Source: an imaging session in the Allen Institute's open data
# The picture on the screen tips a slow seesaw between inhibitory cells in mouse visual cortex

Show a mouse the same photograph every three quarters of a second, and the inhibitory neurons of its primary visual cortex settle into a state that belongs to that photograph. In this mouse, five of eight images drove a small set of interneurons hard on every flash, while a larger set near the cortical surface stayed low. The other three images reversed the balance. The small set weakened at once and the superficial set rose slowly, under one image climbing steadily for twenty seconds although nothing new appeared on the screen.

Averaging over images, or measuring each flash against the moment before it, hides much of this. In the superficial group, the level set by the image was about ten times the response to an average flash.

## The circuit and the experiment

Cortical inhibition comes from several families of cells. From other work, parvalbumin cells inhibit the cell bodies of excitatory neurons, and somatostatin cells inhibit their dendrites. Cells that make vasoactive intestinal peptide (VIP) and somatostatin cells inhibit each other. Neurogliaform and related cells supply much of the inhibition in layer 1.

This 16-week-old female mouse carried the calcium indicator jGCaMP8s in inhibitory neurons of all families. Eight planes, from 34 to 302 µm deep, were imaged about 11 times a second for an hour. They yielded 359 cells, leaving aside duplicates and cells near the drifting edges of the field. Here "shallow" means 34–114 µm (142 cells) and "deep" means 194–302 µm (171 cells). Activity is given as percent change in fluorescence (ΔF/F), and differences as points on that scale. No cell's family is known, so every cell-type label below is a guess.

The mouse was in the first stage of training that uses natural images. An image flashed for 250 ms, followed by 500 ms of grey, and repeated for a median of 14 s before another replaced it. Licking after a change earned water, and licking early postponed the change. The mouse caught 129 of 178 changes (72%). It was still impulsive, and also licked at 21% of the repeats that followed a pause in licking. It ran in short bouts throughout the hour.

## Two groups of interneurons take opposite sides on each image

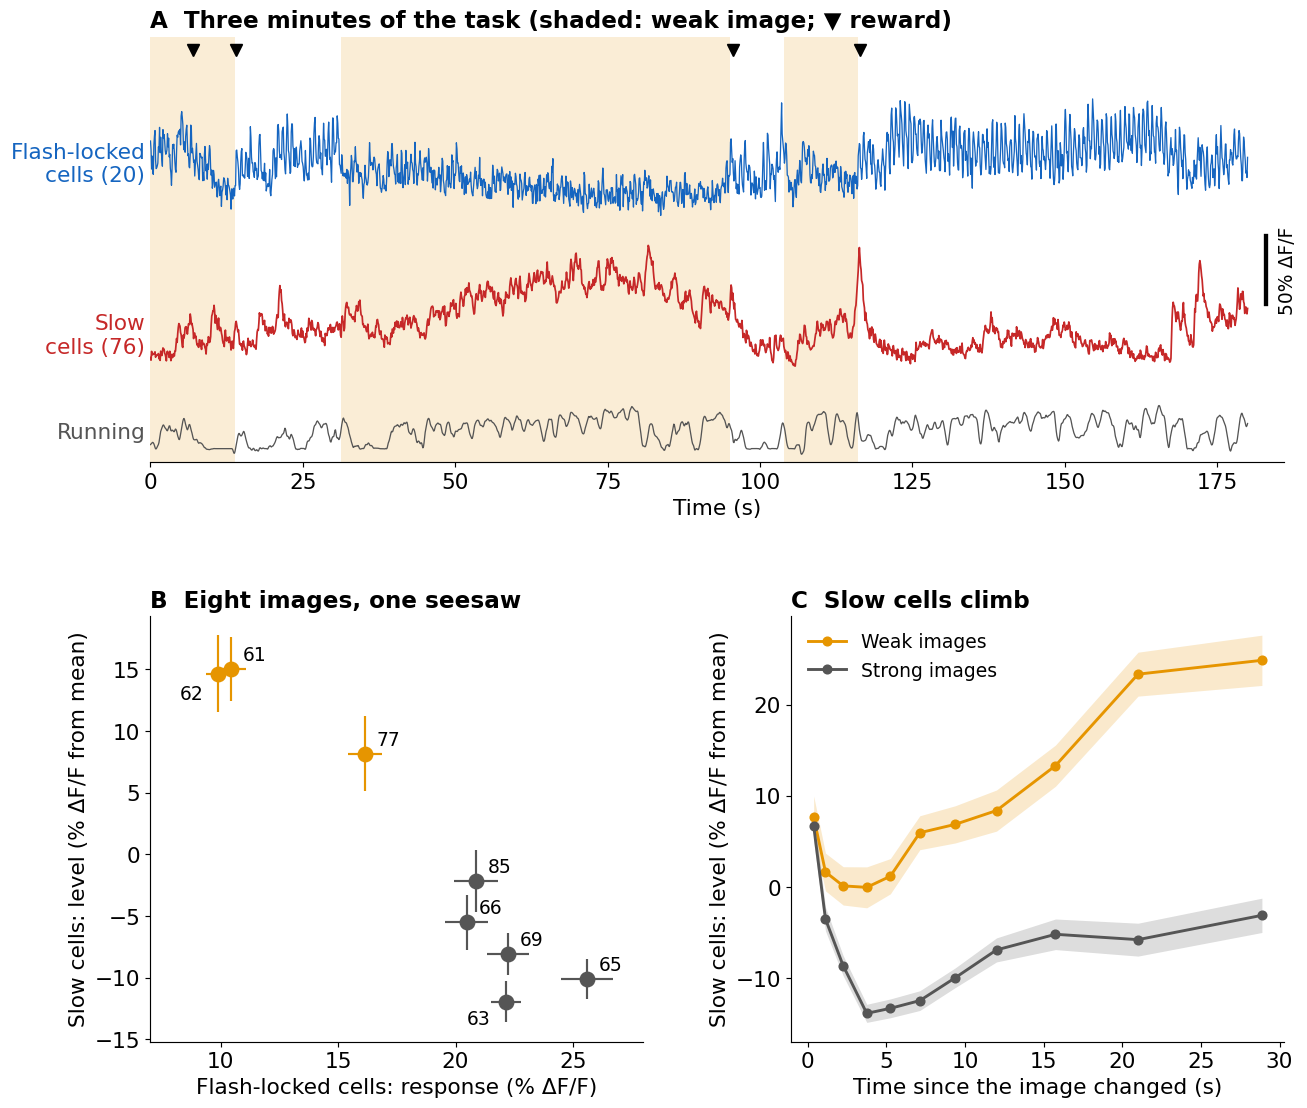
*Figure 1. A: a stretch chosen to show both states; the long climb is under image 61. B: each point is an image, labelled by its catalogue number. C: slow cells after an image first appears, pooled over images. Bars and bands are standard errors.*

Among six sets of cells that fluctuated together, two stood out. Twenty **flash-locked cells**, scattered from 84 to 302 µm, rose by 19% on an average repeated flash and fell back before the next. Seventy-six **slow cells**, 59 of them shallow, rose by only 2% per flash but swung widely over many seconds. The flash-locked group was the more distinct, whereas the slow group shaded into its neighbours.

The flash-locked cells answered five images with 22% and the other three with 12%. I call these strong and weak images, with reference to these cells alone. The slow cells stood 21 points higher under weak images, and all 76 leaned that way. Across the eight images, the flash-locked response and the slow level were almost perfectly opposed (r = −0.96). The opposition held when groups were drawn from one half of the hour and measured in the other (−0.95 and −0.83).

The flash response of the remaining 263 cells bore no relation to the slow level (r = −0.05), though their own level also rose under weak images, by 6 points. The opposition did not come from the glow of surrounding axons and dendrites, the neuropil, which moved in the same direction around both groups. Running widened the gap but did not create it: weak images raised the slow cells by 10 points when the mouse was nearly still and by 22 points when it ran fast.

Whether the groups also oppose each other from moment to moment is less certain. With image, running and reward accounted for, their correlation was −0.41. That figure vanished without neuropil correction, and under one of two alternative groupings.

One candidate mechanism is mutual inhibition between somatostatin and VIP cells. In other work, somatostatin cells prefer high contrast, while VIP cells prefer low contrast and are boosted by running (Millman et al., 2020, eLife). My guess is that the flash-locked cells are somatostatin cells and that many slow cells are VIP or layer 1 cells. The weak images may offer little contrast in the part of the scene that this patch of cortex sees. Opposite inputs to the two groups, with no direct connection, would fit as well.

## The slow cells can take twenty seconds to climb

Responses to a repeated stimulus usually fade. Under weak images the slow cells' level did the reverse (Figure 1C). Between 6–10 s and 18–30 s after the image first appeared, they gained 16 points, rising in 17 of the 21 sequences that early licks prolonged that far. Under strong images they gained 8 points. Image 61 supplied about two thirds of the weak-image gain, with a rise in all eight of its long sequences. The other two weak images gave climbs no larger than two of the strong ones.

Some of this climb accompanied the mouse's return to running after a reward. With running discounted, 10 points remained under weak images (p = 0.004) and an unreliable 2 points under strong ones. The cells also climbed in seven of nine weak-image sequences that began with a missed change, a hint that reward is not required. The way down was much faster. When a strong image replaced a weak one, usually with a reward, half the fall took 1.4 s. Rewarded changes between two weak images brought an equally quick fall, so the speed cannot be credited to the strong image.

When the task ended and the screen stayed grey, the slow cells averaged 122% above baseline, against 33% over the previous ten minutes. The flash-locked cells sat just below baseline. Both trends had begun before the last flash. The 20 s before the task showed the same split, though the mouse was then running fast. A blank screen may act as the weakest image of all.

Release from inhibition could contribute to the climb, since the mean level of the flash-locked cells sank by 6 points as it unfolded. But their main fall, about 14 points, came within two flashes of a switch from strong to weak, well before the slow cells rose. Rising arousal during a long wait, or calcium accumulating in steadily firing cells, may supply the delay.

## The image stays legible while the screen is grey

Most cells followed the flashes: 293 were driven by a repeated image and 14 were suppressed, 10 of the latter shallow. Suppression may be undercounted, because stricter removal of neuropil gave 213 driven and 58 suppressed cells. The median response grew with depth, from 1.9% in shallow cells to 8.4% in deep ones.

The sustained signal showed no such gradient. At the end of the grey gap, 352 of 359 cells held a level that depended on which image was repeating, even with running and reward discounted. The median difference between a cell's best and worst image was 21 points in shallow cells and 20 in deep ones. Shallow cells that look barely visual on an average flash therefore carry a large image signal.

Cells differed enough in their preferences to separate all eight images. Their levels during grey identified the image in about 99% of gaps from held-out sequences, where chance is 12.5%. The 44 cells at 34 µm, in layer 1, reached 81% alone. The pattern was stable, since the first half hour predicted the second with 98% accuracy.

The pattern also lagged the screen. After the first flash of a new image it still indicated the old image 84% of the time. By the third flash it indicated the new one 86% of the time. Such a trace is what a change detector would need, but calcium outlasts spikes. These cells may be holding calcium through the gap without continuing to fire.

## A change more than doubles the flash response

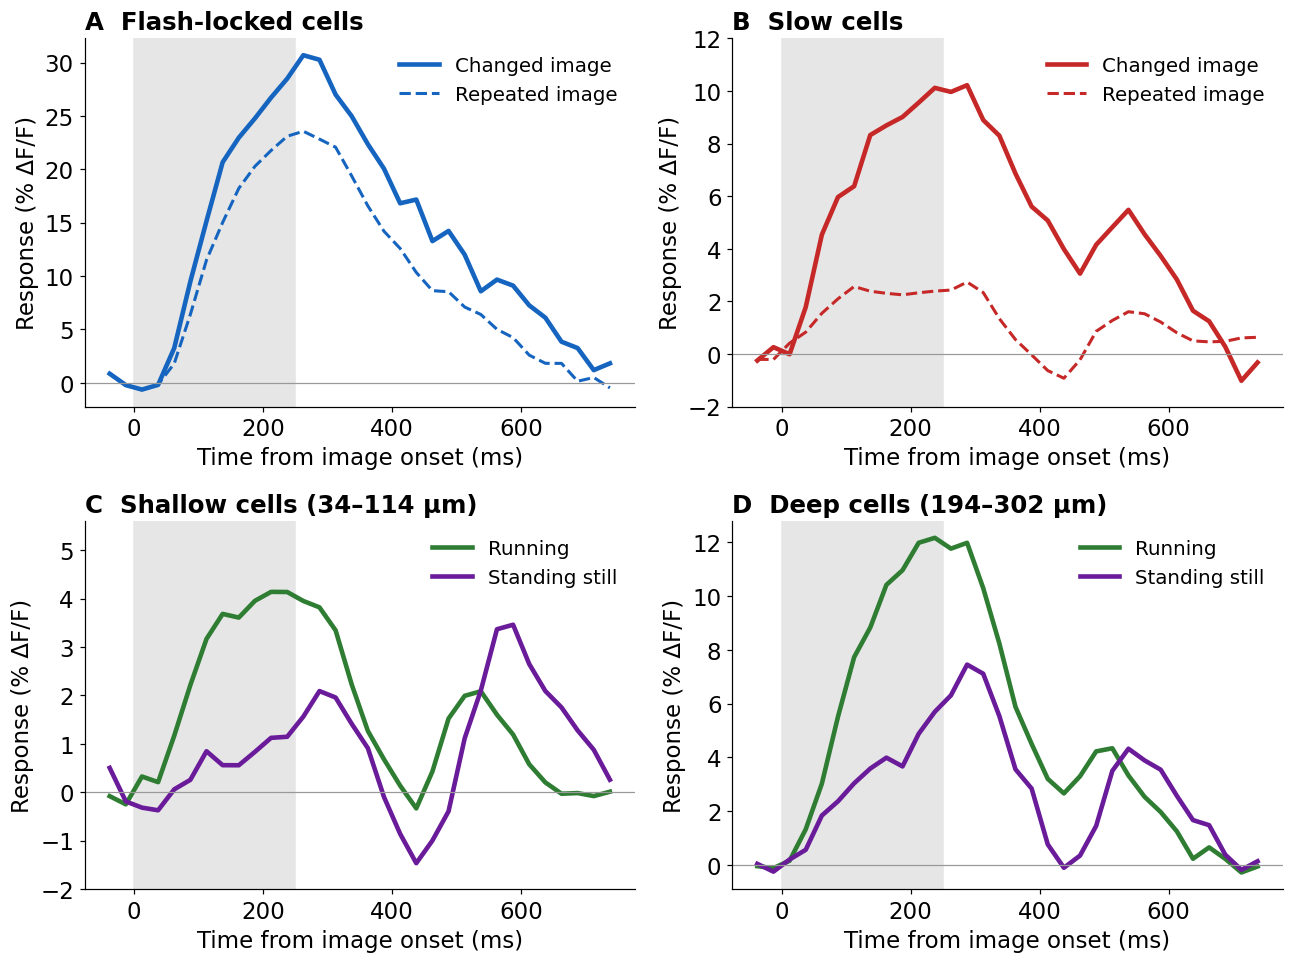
*Figure 2. Mean responses over one flash cycle. Grey shading marks the image. C and D show repeated images with no licking nearby. Vertical scales differ.*

A changed image evoked 14.3% across the population, against 6.1% for the same image when repeated. The change response was larger in 330 cells and smaller in one; 231 cells kept the enhancement under stricter neuropil removal.

The two groups gained in very different proportions (Figure 2A, B). Slow cells quadrupled their response, from 2.2% to 8.9%. Flash-locked cells went only from 19% to 24%. They were also late, reaching half their peak at 114 ms against 74 ms for the slow cells and about 80 ms for the rest, and they lagged on repeats too. The slow cells' early rise may be partly neuropil, since stricter removal delayed it to 100 ms or more.

Across 202 well-driven cells, the time to half peak on repeats mostly lay between 60 and 163 ms. It was reproducible in each cell and unrelated to depth.

A plausible mechanism is that most of these interneurons receive fast excitation that adapts with repetition, and that a new image arrives through rested synapses. The later, sustained rise of the flash-locked cells fits the facilitating synapses known to drive somatostatin cells.

Learning may matter here. In extensively trained mice, familiar images suppress VIP cells, which ramp up between flashes, whereas novel images drive them (Garrett et al., 2020, eLife). Only 5 of the 76 slow cells here were suppressed by repeated flashes, or 23 under stricter neuropil removal. Yet strong images held their level down, so if they are VIP cells they fit neither pattern cleanly.

## A second wave follows after the image has gone

The average flash produced a second wave. Activity dipped about 440 ms after image onset and peaked again between 500 and 600 ms, roughly 300 ms after the screen had turned grey. An outright rebound appeared in 134 cells, including 58% of shallow and 21% of deep cells. That contrast arises largely because the wave in deep cells rides on the decay of a bigger first response. Measured above the decay, it was about 1.8 points at both depths. The flash-locked cells lacked it by either measure.

When the mouse stood still, the response to the image itself shrank by half or more, but the rebound persisted at both depths (Figure 2C, D). In shallow cells of a still mouse, the second wave was the larger of the two. It therefore does not come from footsteps, and 121 cells retained it under stricter neuropil removal.

The wave could be a delayed response to the image's disappearance, a rebound from inhibition, or one cycle of a network rhythm. Familiar stimuli are known to evoke oscillations near 5 Hz in this area (Gao et al., 2021, Journal of Neuroscience). Every flash here had the same duration, so the session cannot separate these possibilities.

## Reward is followed by seconds of reduced inhibitory activity

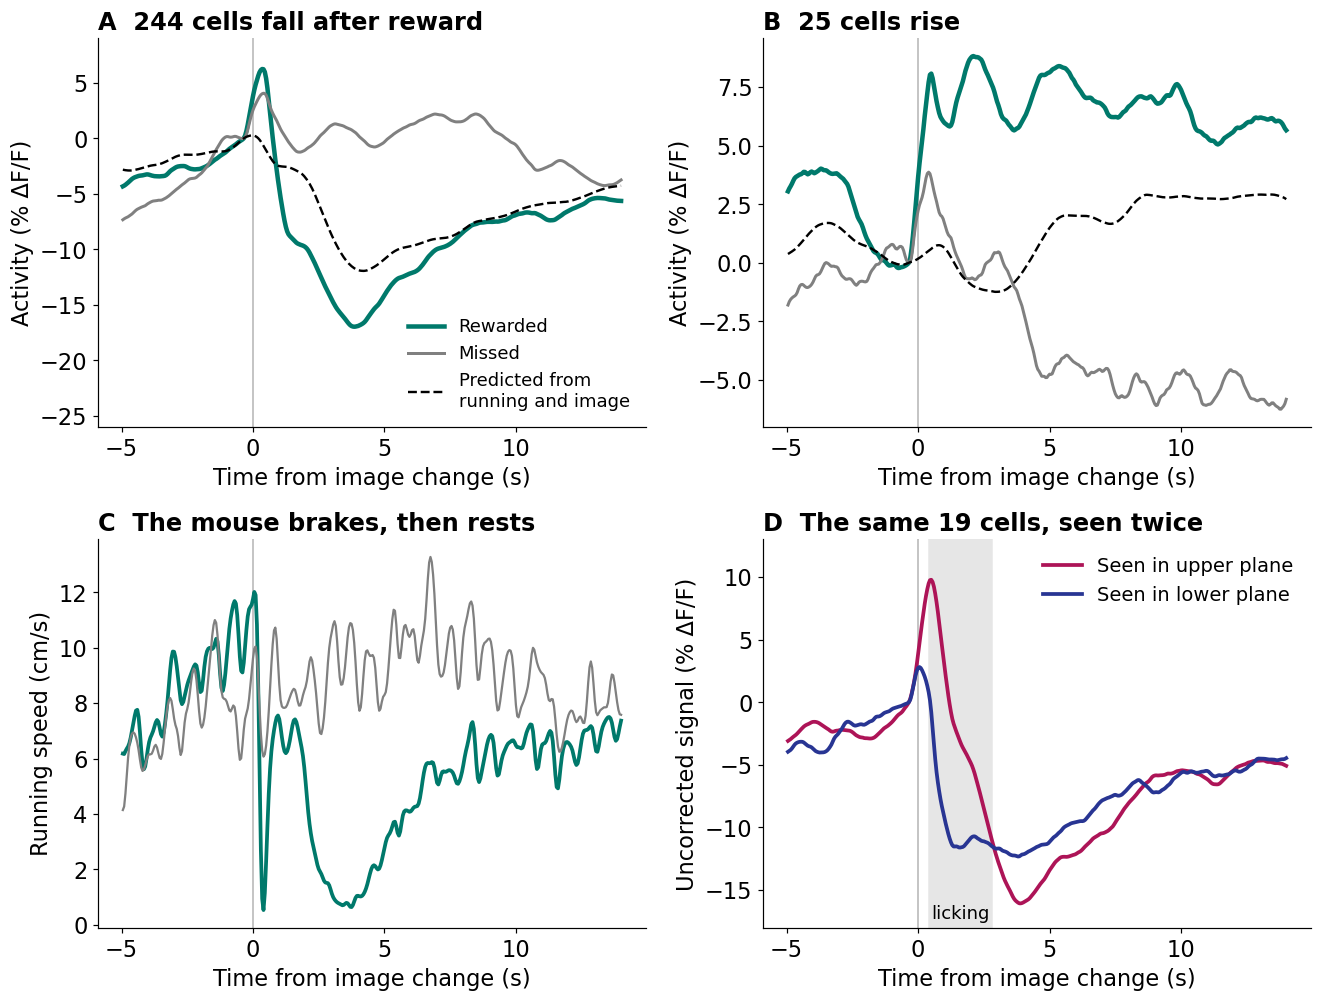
*Figure 3. A, B: activity after rewarded and missed changes, smoothed over one flash cycle. The dashed prediction in A is an upper estimate. C: running on the same trials. D: cells visible in two neighbouring planes disagree during licking and agree afterwards.*

Three to six seconds after a rewarded change, 244 cells (68%) were below their earlier level, by 15 points on average. They reached bottom near 4 s and had recovered halfway by 8 s. No cell fell reliably after missed changes.

About half of this fall is what stopping alone produces. The mouse slowed from 11 to 2 cm/s, and similar stops without reward lowered the same cells by about 7 points. The cells most tied to running at other times fell furthest (r = −0.95 across cells). Running and image identity together predicted 50–72% of the fall, depending on how they were fitted. The remainder leaves room for an effect of drinking or of declining arousal. Withdrawal of the cholinergic drive that accompanies locomotion is a possible cause.

Reward activates most VIP cells across the cortex in mice learning an auditory task, though more slowly in visual cortex (Szadai et al., 2022, eLife). The slow cells showed no such rise. From 0.25 to 1 s after water arrived, 57 of the 76 were below their earlier level and only two were above it, and the group stayed low for seconds. Either this counts against their being VIP cells, or an expected reward that brings a running mouse to a halt acts differently.

Twenty-five cells went the other way and rose by 7 points, or by 4 points against an earlier baseline. Twenty-one of them were shallow, and 22 were more active at low running speeds elsewhere in the session. They may be cells that favour rest. Some superficial VIP and neurogliaform subtypes are known to do so (Bugeon et al., 2022, Nature).

One striking pattern proved largely false. At unrewarded licks, about 90 cells brightened and 200 dimmed, as though licking split the population in two. But 19 cells were visible in two planes at once, and 15 of them brightened in one plane while dimming in the other. The brain was moving through the focus as the mouse braked and licked (Figure 3D). The later fall is real, since the two views agreed on its direction in 18 of the 19 cells. The other results here allow for this movement as far as it could be estimated.

## The cells signal changes that the mouse ignores

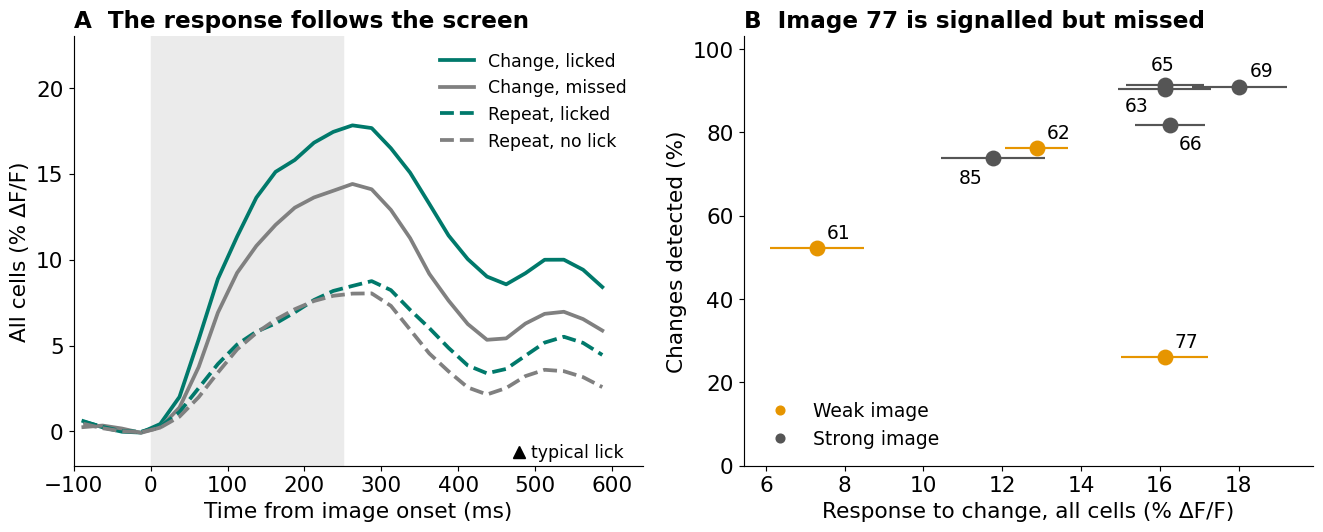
*Figure 4. A: population response by stimulus and action, pooled over images. B: detection of each incoming image against the response it evoked.*

The mouse's first visible reaction was to brake. On detected changes it began slowing about 150 ms after image onset, well ahead of the lick at a median of 480 ms. The extra inhibitory response to a change was half grown by 80 ms, so it preceded both movements.

That response followed the screen more closely than the decision. On a scale where 0.5 is chance and 1 is perfect, the population distinguished changes from repeats at 0.97 when the mouse licked and at 0.90 when it missed. For a given image, detected changes evoked only about 2 points more than missed ones, an unreliable difference. The mouse was also running faster before the changes it caught (11 against 7 cm/s).

Mistaken licks at repeats came with no enlarged population response. The pattern across cells did anticipate them at 150–300 ms, with a score of 0.72, but brain movement alone scored 0.66. Activity before the flash predicted neither detections (0.47) nor mistaken licks (0.52). The position of the seesaw just before a change did not predict whether the mouse would catch it.

The incoming image mattered far more. The mouse caught 86% of changes to strong images and 51% of changes to weak ones. It is tempting to credit the flash-locked cells, but one weak image was detected well, and the relation across eight images was unreliable (r = 0.58, p = 0.13).

Image 77 is the clearest dissociation. The mouse caught only 6 of 23 changes to it. Yet the missed changes to this image evoked 15.4%, well above the 9% of its repeats and as much as the 15.2% evoked by the average detected change. The signal had reached visual cortex. My guess is that the circuits reading it had not yet learned to treat every kind of change alike.

## What this suggests about the circuit

In this one mouse, inhibitory activity in upper visual cortex worked on two timescales. A brief pulse, largest in deep cells, marked each flash and more than doubled at a change. Beneath it lay a level that depended on the image, on how long that image had been repeating, and on whether the mouse was running.

If the proposed cell identities are right, weak images reduce somatostatin inhibition on the dendrites of excitatory cells within two flashes, and VIP or layer 1 activity builds up afterwards. That would be a gain control matched to the scene. Excitatory cells were not recorded, so this consequence remains a prediction. Molecular identification of the two groups, and silencing the flash-locked cells during a strong image, would test it.

